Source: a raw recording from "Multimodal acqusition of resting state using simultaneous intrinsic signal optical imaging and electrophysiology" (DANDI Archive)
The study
The sensorimotor cortex of two anesthetized squirrel monkeys was recorded at rest over 35 sessions, with intrinsic signal optical imaging and a 32-channel linear electrode array at the same time, so that spontaneous blood-related fluctuations can be compared with local neural activity.

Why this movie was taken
It is one session of that collection, not chosen for what it shows, and may be uneventful. Adult male monkey W (6 years), array in motor/premotor cortex, no stimulus. Label-free widefield imaging at 630 nm. Left panel: still reference image of the surface vessels, contrast-stretched and repeated in every frame. Right panel: reflectance change (dR/R); mid-gray is none, darker usually means more deoxygenated hemoglobin, brighter less; a slow, indirect sign of neural activity that does not resolve single cells. Harsh black-and-white speckle is likely glare, the electrode or noise. Fixed contrast, -0.049% to +0.049%. The movie is the authors' processed signal, apparently filtered to slow fluctuations; raw frames (2 per s) were averaged in pairs and smoothed by 0.7 px. 160 frames, 1 s apart, 0 to 159 s, an excerpt (raw frames 731-1050 of 1810). No motion correction was added. Scale not recorded; the view may be rotated or mirrored. The electrode signals are not shown.

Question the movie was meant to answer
Does reflectance of the cortical surface change spontaneously at rest, and if so where, when and in which direction?

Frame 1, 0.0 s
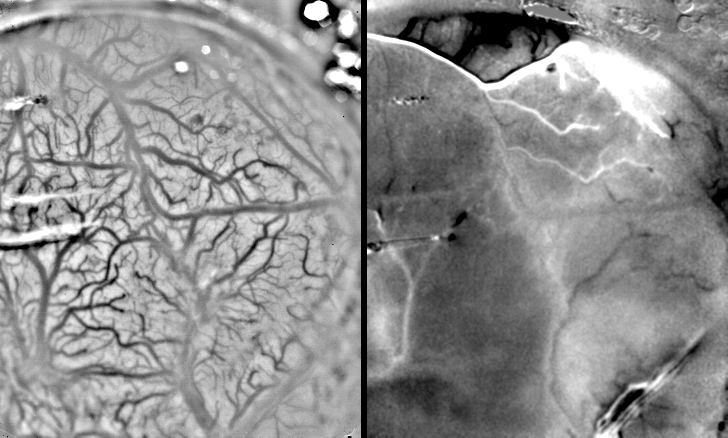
This is the exposed sensorimotor cortex of an anesthetized squirrel monkey. Surface arteries feed a dense capillary bed around neurons and glia, and veins drain the blood back across the surface. Neurons and astrocytes normally adjust arteriole tone, so local activity alters blood flow and oxygenation within seconds. Vessels also fluctuate on their own through slow vasomotion and changes in blood pressure or breathing. At 630 nm deoxyhemoglobin absorbs far more than oxyhemoglobin, so reflectance mainly follows deoxygenated blood. With no stimulus, the experiment asks how this balance wanders at rest.

At this moment the cortex is not uniform. Two branching vessels on one side of the long central trunk are brighter than their baseline, as is a forked vessel near the electrode side. The first two match dark branches in the reference, so they are probably veins carrying less deoxygenated blood. Tissue across the trunk is mildly darker, suggesting slightly more deoxyhemoglobin, while tissue on the opposite lower side is lighter. The large transverse vessel stays near neutral or slightly dark, so drainage territories differ. The saturated band at the exposure's margin could be blood volume, fluid or brain movement, and one frame cannot separate these.

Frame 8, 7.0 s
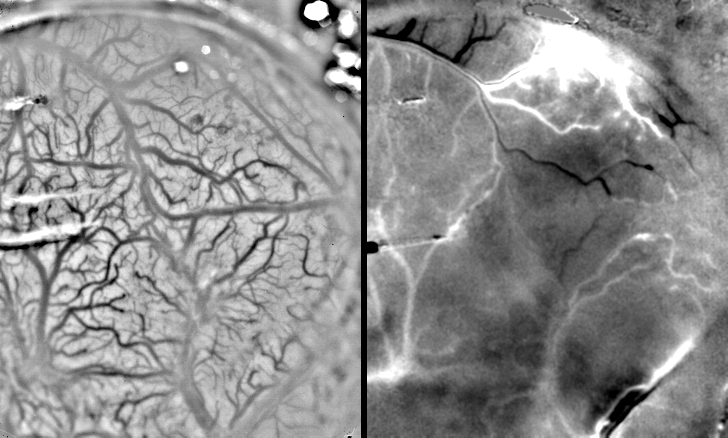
The cortex is redistributing blood oxygenation territory by territory. Of the two veins that were bright together, the one nearer the exposure's margin stays strongly bright, while its neighbour turns from bright to dark between 2 and 4 s and darkens further, along with nearby tissue. It is probably now carrying more deoxygenated blood, so the pair do not share one drainage state.

On the lower side of the trunk the order differs. Tissue there begins bright and fades, while its looping vessels switch from dark to bright by 4 s and keep strengthening. That fits oxygen-rich blood leaving the capillary bed and reaching the veins seconds later, though vessel-diameter changes could contribute. Across the trunk, tissue above the electrode lightens and its vessels brighten, whereas tissue below lightens only in patches.

These opposite changes cannot rule out a blood-pressure or breathing effect. The average over the whole panel is held near zero in every frame, so any uniform change has been removed and some territories must oppose others. Local vasomotion, neural activity and unevenly arriving systemic changes could all drive what remains.

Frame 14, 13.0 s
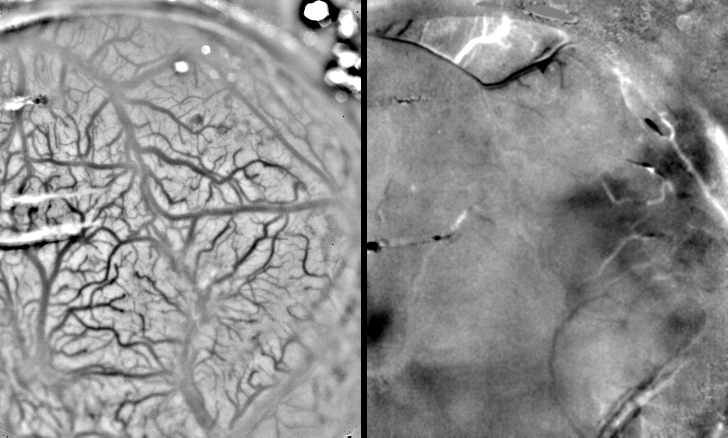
The cortex is relaxing from its earlier extremes, and some territories are reversing. The bright vein near the margin fades to near neutral by 13 s, with the tissue around it. Its dark neighbour also fades by about 11 s, so the two veins converge from opposite sides. Beyond the upper trunk, a branching tributary that was dark turns bright by 10 s. From about 12 s its brightness continues along the near edge of the trunk, but only on the upper-end side of where it enters, while the trunk's core darkens. That looks like a stream of better-oxygenated venous blood joining a darker one without mixing, so the trunk probably drains toward its upper end.

On the lower side, the collecting vessel turns from bright to dark by about 8-10 s, some 2 s after nearby tissue had darkened, and that tissue then lightens. This supports the tissue-first, vein-later order suggested before. Dark tissue around the transverse vessel retreats toward its outer end, while the vessels near the electrode fade and a focal dark spot, first dark at about 8 s, deepens beside them.

Reversals over several seconds fit slow vasomotion, as known in other cortex, but the temporal filter could exaggerate such swings, and neural drive remains possible.

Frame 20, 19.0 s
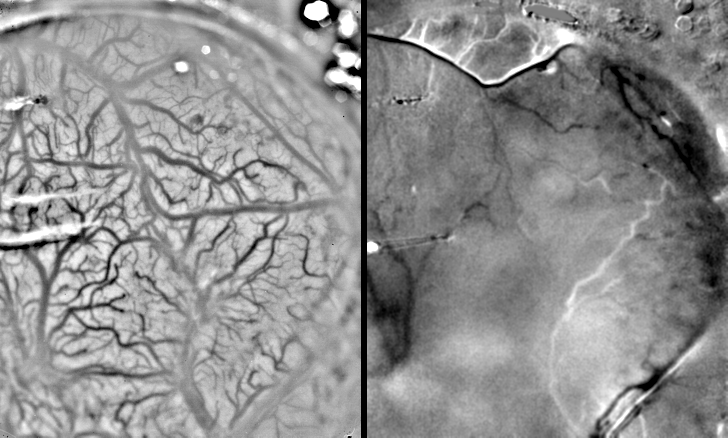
The cortex is passing its oxygenation swings through surface veins, in both directions at once. Beside the electrode, the focal dark spot fades between 15 and 19 s as the forked vessels around it darken. Along the exposure's margin an oblique vessel turns from bright to dark between 14 and 18 s, almost together along its length, through tissue that was already dark. Both sites are probably now draining blood richer in deoxyhemoglobin.

The opposite happens below the transverse vessel, where the dark surround clears. The collecting vessel's lower trunk brightens from 15 s, in step with the tissue beside it, and its winding upper course follows about 1-2 s later. Simple downstream washout would give the reverse order, so local inflow along the lower trunk or staggered changes in vessel tone are likelier.

The upper trunk stays divided lengthwise. Its core darkens steadily while the edge that receives the bright tributary remains bright, and from 16-17 s the branch at its bend gains a bright edge on the same side. Unmixed streams of differently oxygenated venous blood explain this better than movement, which should shift both edges alike.

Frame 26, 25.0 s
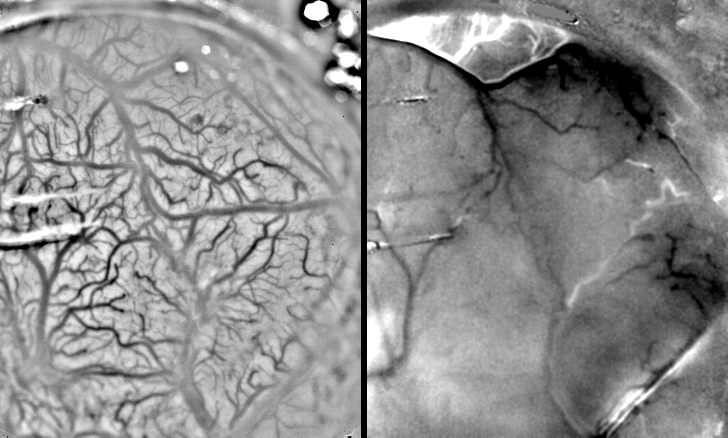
The cortex is reversing territory by territory, and capillary tissue slightly leads the lower vessel that drains it. Below the winding collecting vessel, bright tissue fades from 21-22 s and is dark by 24 s; the vessel's lower trunk loses its brightness about 1 s afterward, while its upper segment is still bright at 25 s. Between the arms of the forked vessel beside the electrode, tissue flips from dark to bright by 22 s, yet the fork stays dark and only weakens. Along the outer margin, branching vessels darken from 22 s in tissue that was already dark. These delays could be oxygenation changes passing from tissue into veins.

The central trunk's middle stretch, already darkening at 20 s, darkens strongly by 25 s, and the dark signal extends from the upper part toward the collecting vessel. If the trunk drains toward its upper end, this order runs against the flow, so successive tributaries turning darker, dilation or added blood volume is likelier than dark blood moving along it.

Beyond the upper trunk, tissue and tributaries brighten to saturation and keep the adjoining trunk edge bright while its core stays dark. The abrupt boundary fits separate drainage streams and supplies, though blood volume could contribute.

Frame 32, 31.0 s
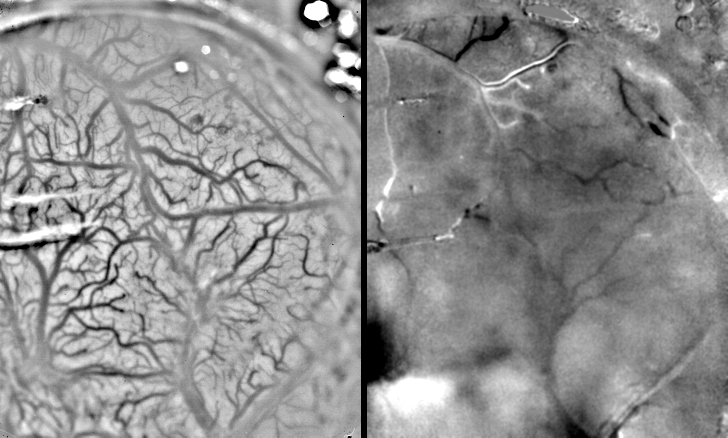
The cortex is swinging back toward neutral, with its territories out of step. Below the winding collecting vessel, tissue is darkest near 27 s, clears from 28 s and turns lighter by 31 s. The vessel's lower trunk is dark from 26 s and peaks at about 28-29 s, 1-2 s behind that tissue, whereas its upper course loses its brightness only by 28 s and becomes dark by 30-31 s. Its upper course probably drains a different bed. Along the outer margin, dark tissue also recedes, leaving a sharply dark vessel. Of the original vein pair, the inner one darkens to a peak near 28-29 s as its neighbour fades.

That neighbour and small branches beside the upper trunk brighten from 28 s, starting at their trunk ends. That order does not fit simple drainage into the trunk; arteriolar inflow or narrowing could explain it. Beyond the trunk, saturated tissue falls to near neutral by 29 s, then its tributary turns dark together with the trunk edge it feeds, while the branch at the trunk's bend turns bright. Each stream keeps its own state, as expected of separate drainage.

Below the electrode, the fork fades, and a dark patch appears abruptly at 30 s beside bright tissue, a new focal deoxygenation or blood-volume rise.

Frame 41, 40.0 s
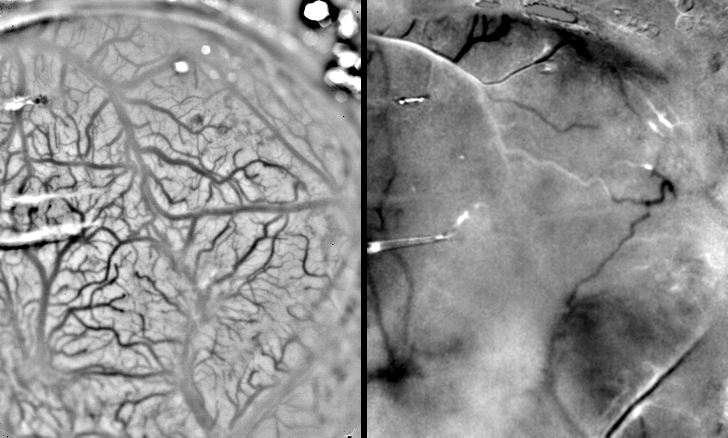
The cortex is sending a new wave of deoxygenation into several territories, and veins again carry what tissue held earlier. Below the electrode, the saturated dark patch shrinks from 34 to 38 s while two converging veins darken, sharpening down to their junction and staying dark at 40 s. That is probably deoxyhemoglobin-rich blood leaving tissue, and it makes the patch look less like an isolated artifact.

Below the winding collecting vessel, tissue that was bright until 34 s turns dark by 37-38 s and keeps deepening. The vessel was already darkening, most strongly near the transverse vessel, so this tissue cannot be its only source; it may be draining the transverse surround, which was dark at 31 s and has since cleared.

The upper central trunk brightens late, and at 38-40 s so does the trunk end of the inner vein, while that vein's outer loop stays dark. Fresher blood must therefore enter along the vein's course, or its tone changes from the trunk end. The branch at the trunk's bend loses its brightness by 40 s and its tributaries beyond the trunk are dark. The dark and light bands lying side by side in the trunk fit unmixed venous streams from these sources, though a change in diameter could contribute.

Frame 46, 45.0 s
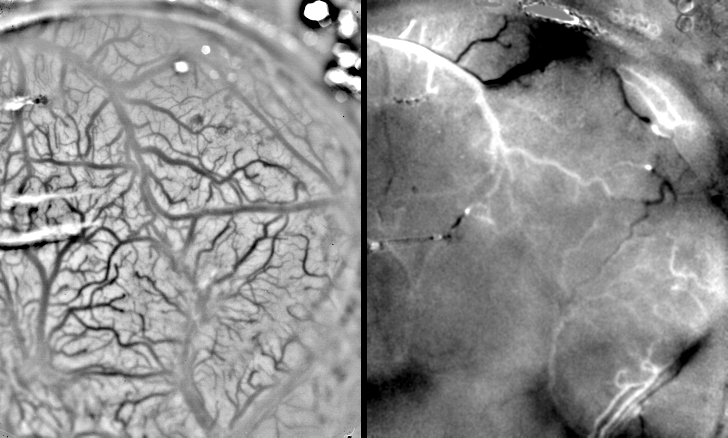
The cortex is now clearing deoxygenated blood from its lower side while the central trunk becomes much brighter. Below the winding collecting vessel, the dark tissue fades steadily from 41 s, and the tissue toward the outer margin lightens. Fine vessels from that lighter tissue brighten toward the collecting vessel, whose lower trunk turns bright at 44-45 s as its upper course loses its darkness. This again fits oxygen-rich blood following tissue into veins, as does the fading of the two converging veins below the electrode.

The central trunk differs: brightness strengthens along its upper part first, reaches the lower junction by 42-43 s, then appears in fine branches fanning beyond it. Drainage toward the upper end would give the opposite order, so successive tributaries receiving fresher blood, or a travelling change in vessel tone, is likelier. The inner vein is bright near the trunk while its outer loop is still dark, so that loop is not the source.

Beyond the trunk, the branch at its bend becomes broadly dark with the marginal tissue, probably with pooled or deoxygenated blood, beside the bright core of the trunk. That contrast marks separate territories, but it does not exclude a systemic drive, because the frame-wide average has been removed.

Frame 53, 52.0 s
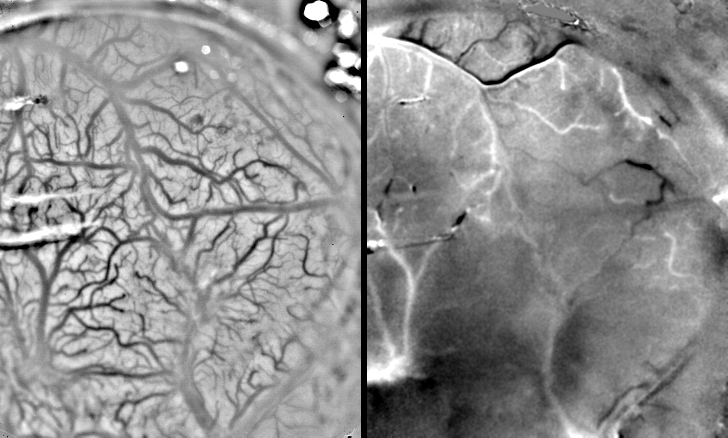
The cortex is clearing oxygen-rich blood into its veins while new deoxygenation starts in some of the tissue behind them. Along the outer margin, bright tissue fades through 48 s, and the dark vessel beside it loses contrast and turns bright by 50-52 s. Tissue touching that vessel turns bright in step with it, however, so this need not be blood passing from the outer tissue into the vein. The lower collecting vessel brightens toward its outlet as the tissue flanking it darkens, which does extend the tissue-first, vein-later pattern.

The original vein pair separates again. The inner vein loses its brightness and darkens at its outer tributaries by 47-48 s, then progressively toward the trunk, as expected of deoxygenated blood draining inward. Its neighbour brightens first near the trunk and then outward, which simple drainage does not explain.

Below the electrode, the two converging veins turn bright down to a saturated junction, although nearby tissue is neutral or dark; a remote source or narrowing is possible. Beyond the trunk, the broad dark pool shrinks to a sharp vessel with a bright edge. Its diffuse part was therefore probably blood in tissue, while the edged line that remains could be two unmixed venous streams.

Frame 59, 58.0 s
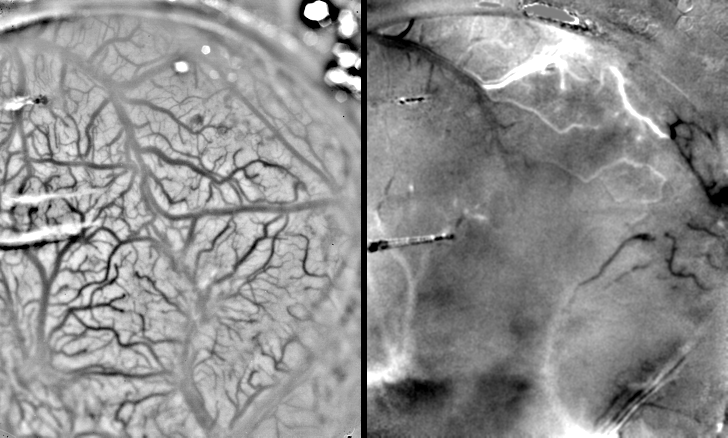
The cortex is reversing its main surface vessels, and the central trunk darkens from its upper end again. Its brightness fades from 54 s, then the upper trunk and fine branches turn dark by 57-58 s while the lower junction is only losing brightness. The trunk has now darkened, brightened and darkened in the same order, which makes a spreading signal likelier than a chance sequence. In the reference the trunk is paler than its branches, but the dark veins run into it and their signals continue along it as separate streams, so it is probably a vein. The spread from its upper end then runs against drainage, and suggests tissue and tributaries darkening in turn, or a change in vessel tone or volume, although an artery alongside remains possible.

The inner vein does behave like drainage: its dark outer loop clears by 55 s and brightens by 57-58 s, while its trunk end is still faintly dark. Likewise, tributaries at the outer margin and the upper collecting vessel darken from 54 s, with the lower vessel still bright.

Beyond the trunk, the dark branch thins and flips to saturated brightness with its surrounding tissue. That spread into tissue suggests less deoxygenated blood, with its edges marking neighbouring streams.

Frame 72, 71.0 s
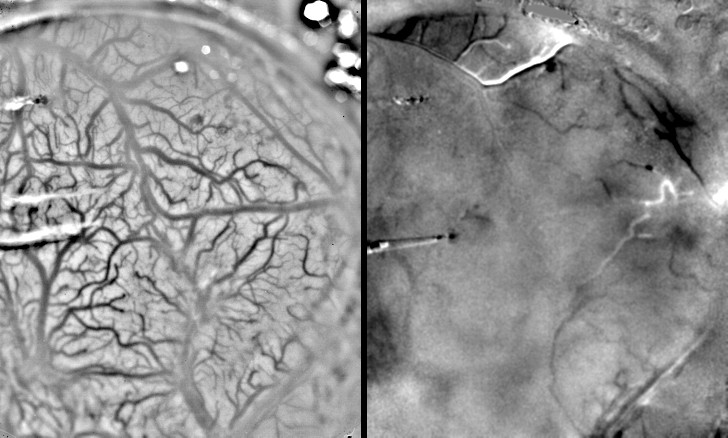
The cortex is passing a wave of darkening down its central trunk, and it clears in the same order. From 60 to 64 s the upper trunk, its fine branches and the tissue beside it darken strongly. The darkest moment comes at about 62 s at the upper trunk, 63-64 s along the trunk and 67 s in the branches near the electrode tip, and by 71 s the signal is almost gone. Its spread into tissue and into tributaries on both sides makes movement alone unlikely. Running against the trunk's probable drainage, it is better read as a travelling change in vessel tone or blood volume, or as tissue deoxygenating in sequence, than as dark blood moving along the vein. In anesthetized rats, slow vasomotion does travel along surface arteries, proximal branches leading by about 1 s [PMC12715225].

Veins still follow tissue elsewhere. Inside the curve of the lower collecting vessel, tissue darkens at 62-64 s while the vessel is bright. The tissue then lightens, and the lower vessel is dark by 71 s, with its upper course still bright. The vein near the margin loses its brightness by 64-66 s and becomes a dark branching network by 69 s, probably carrying more deoxygenated blood.

Below the electrode, dark patches recede by 62 s as the converging veins turn dark against bright tissue, then fade; a patch darkens there again from 70 s.

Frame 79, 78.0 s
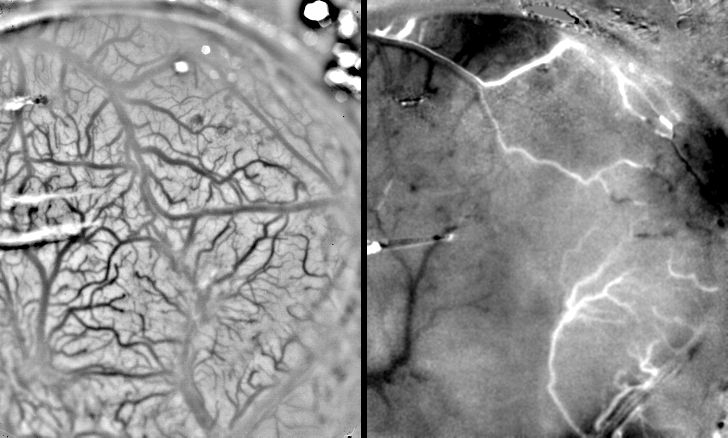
The cortex is sending oxygen-richer blood into several major veins at once, a more synchronous change than before. Between 74 and 76 s, the inner vein and the lower collecting vessel with its tributaries brighten, then strengthen. The marginal vein turns from dark to bright from its upper arms. Because tissue inside the collecting vessel's curve had already lightened, tissue-first drainage still fits there. The inner vein brightens near the trunk before its outer end, so staggered input or vessel tone is needed.

Below the electrode, the two converging veins instead darken from 73-74 s as the dark tissue beside them recedes. Tissue at the transverse vessel's outer end flips from saturated bright to dark. With the frame-wide average held constant, opposition of this kind is partly built in, so it cannot exclude a systemic cause acting unevenly.

The inner vein's brightness continues as a thread up the trunk, beside a second bright stream from the branch at the trunk's bend and a darker one along the opposite edge. These parallel lanes are what unmixed venous blood from several tributaries would produce, and they support a vein draining toward its upper end.

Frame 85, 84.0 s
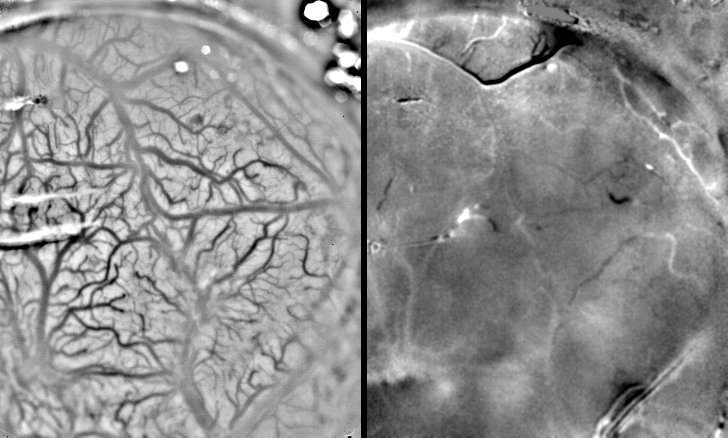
The cortex is losing its synchronous wave of oxygen-rich venous blood. The inner vein's outer arms lose brightness by about 81 s while its course toward the trunk is still faintly bright at 82 s, and the outer end then turns dark. That order fits inward drainage better than its brightening did. The lower collecting vessel fades too, and one tributary is dark by 84 s although tissue near its junction stays light, so that tissue cannot be its only source.

At the transverse vessel's outer end, the dark tissue shrinks as brightness advances along the marginal vessel beside it, from its upper fork outward. Less deoxygenated blood is probably moving through, though a travelling change in tone is possible. Below the electrode, the converging veins clear and become slightly bright, while deeper tissue stays dark.

Beyond the trunk, the branch flips from saturated bright to dark as its surrounding tissue lightens. Its darkness begins along one edge at 81 s, so a diameter change or slight movement may contribute.

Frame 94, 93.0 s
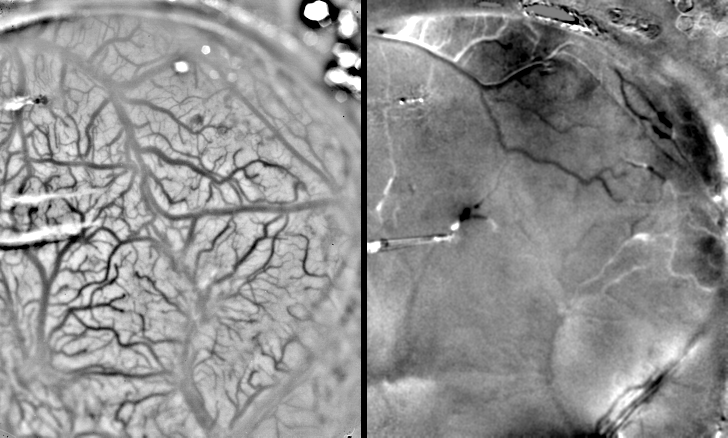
The cortex holds a strongly divided pattern, then reverses much of it within about 3 s. From 86 to 90 s the marginal vein and nearby tissue become intensely bright, and the converging veins below the electrode brighten to their junction. Meanwhile tissue between the trunk and the lower collecting vessel darkens, ending sharply along the trunk, as expected if separate supplies meet there.

Between 90 and 93 s these changes collapse together. A shared trigger, such as blood pressure or neural state, could act on territories with different starting states; but because the frame-wide average is held constant, a strong swing in one territory also forces some opposite change elsewhere. Outer marginal tissue is dark by 92 s and the vein's fork by 93 s, but the tissue touching the fork turns with it or just after, so the outer lead need not be capillary blood reaching this vein. The inner vein's short dark outer segment becomes continuous with the upper trunk, probably carrying deoxyhemoglobin-rich blood inward, which supports a venous trunk. The collecting vessel's tributaries brighten as their tissue clears. Beyond the trunk, the branch at its bend loses its saturated darkness.

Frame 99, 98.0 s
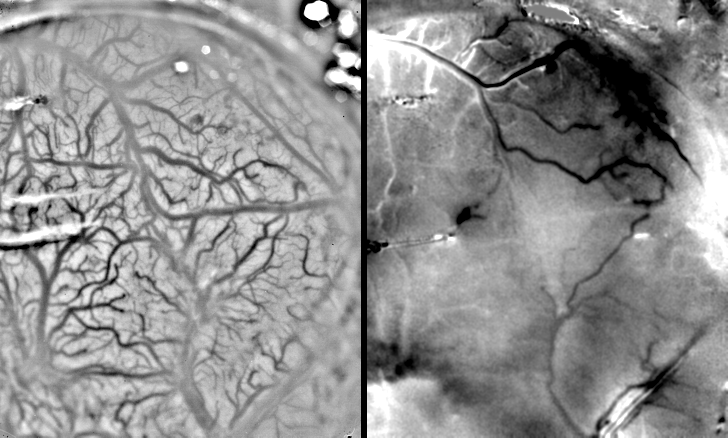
The cortex is loading its surface veins with deoxygenated blood across several territories, roughly the inverse of the oxygen-rich wave at 74-78 s. The marginal vein's dark fork thickens from 94 s and merges by 96-98 s with a saturated, ragged pool in adjacent tissue, so venous dilation or added blood volume may accompany deoxygenation. Outer marginal tissue, dark until about 96 s, then turns strongly bright while the vein and the tissue touching it stay dark. These are two neighbouring beds in opposite states, rather than clear evidence of blood passing from one to the other.

The inner vein and its neighbour darken together. Because the inner vein's outer loop fills in slightly after its trunk end, inward drainage from that loop alone cannot explain it; inputs along its length are likelier. The collecting vessel turns dark from its upper end at 94-95 s down to the junction by 96-97 s, consistent with downstream flow. Tissue between it and the trunk lightens meanwhile, suggesting fresher capillary blood behind the venous wave.

Beyond the trunk, the branch at its bend flips from bright to broadly dark, and the trunk carries its dark stream beside that of the inner vein, with bright edges fed by other tributaries. A shared trigger is plausible, but opposite tissue responses are partly imposed by the constant frame average, so local supply is not proven by them.

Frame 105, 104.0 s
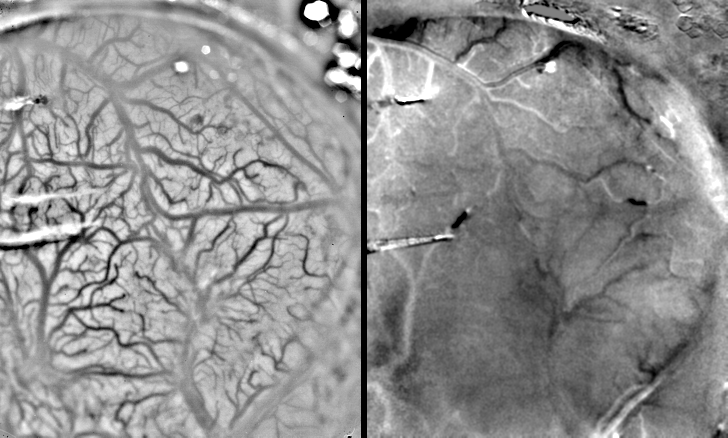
The cortex is unloading the deoxygenated venous blood that filled its surface veins, and contrast is falling across most territories. At the outer margin, the ragged pool breaks up at 100 s into separate vein limbs with short tributary stubs, then thins to one narrow vein by 104 s. The pool was therefore probably deoxygenated blood in fine tributaries and tissue as well as the vein. Tissue touching the vein loses most of its darkness by 103 s, while the vein itself is still strongly dark, so clearance here does run tissue first, vein later.

The inner vein's neighbour brightens from its trunk end at 100-101 s and then outward. Simple inward washout should clear upstream first, so fresher inflow near the trunk or a change in vessel tone is likelier. The inner vein's outer loop splits: one limb brightens while the other stays dark, suggesting tributaries with separate sources.

Around the collecting vessel, tributaries darken toward the junction from 100 s as its upper course becomes faintly bright by 103-104 s. Deoxygenation is thus shifting between drainage branches rather than ending everywhere.

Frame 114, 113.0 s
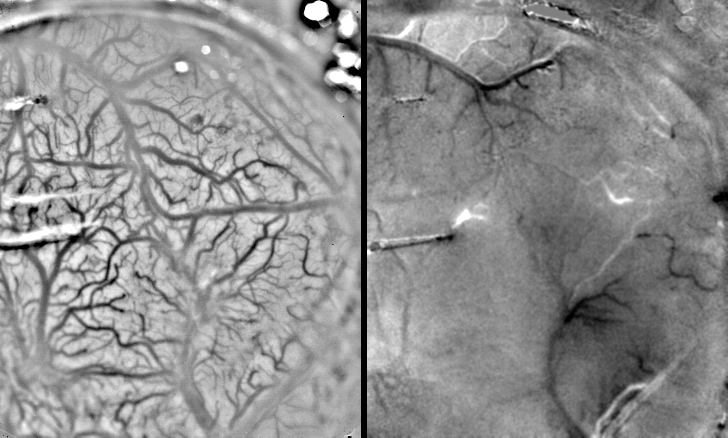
The cortex is sending another wave of darkening down the upper trunk while the deoxygenated territory shifts on the lower side. The trunk and its side branches lose their brightness from 106 s. They darken from the upper end by 108 s, and by 112-113 s the dark signal reaches the fine branches fanning toward the centre. This repeats the earlier order, against the trunk's probable drainage, so tributaries darkening in turn, dilation or added volume could explain it. The trunk's remaining bright edge follows bright tributaries entering from beyond it.

Inside the lower collecting vessel's curve, tissue toward the outer margin is dark by 107-108 s. Tissue and tributaries at the junction then darken from 110 s, as expected if deoxygenated blood drains inward. The straight branch above stays bright, so two differently oxygenated streams probably meet there.

Below the electrode, dark tissue lightens as its bright veins fade, again with veins lagging. In the inner vein's loop, brightness advances along the lower limb from its inner end, replacing the dark outer end by about 110-111 s; that is fresher blood or a tone change moving outward, not simple drainage. At the electrode tip, small branches turn from dark to bright near 105-107 s; reflection may intensify them, but their branching form suggests vessels.

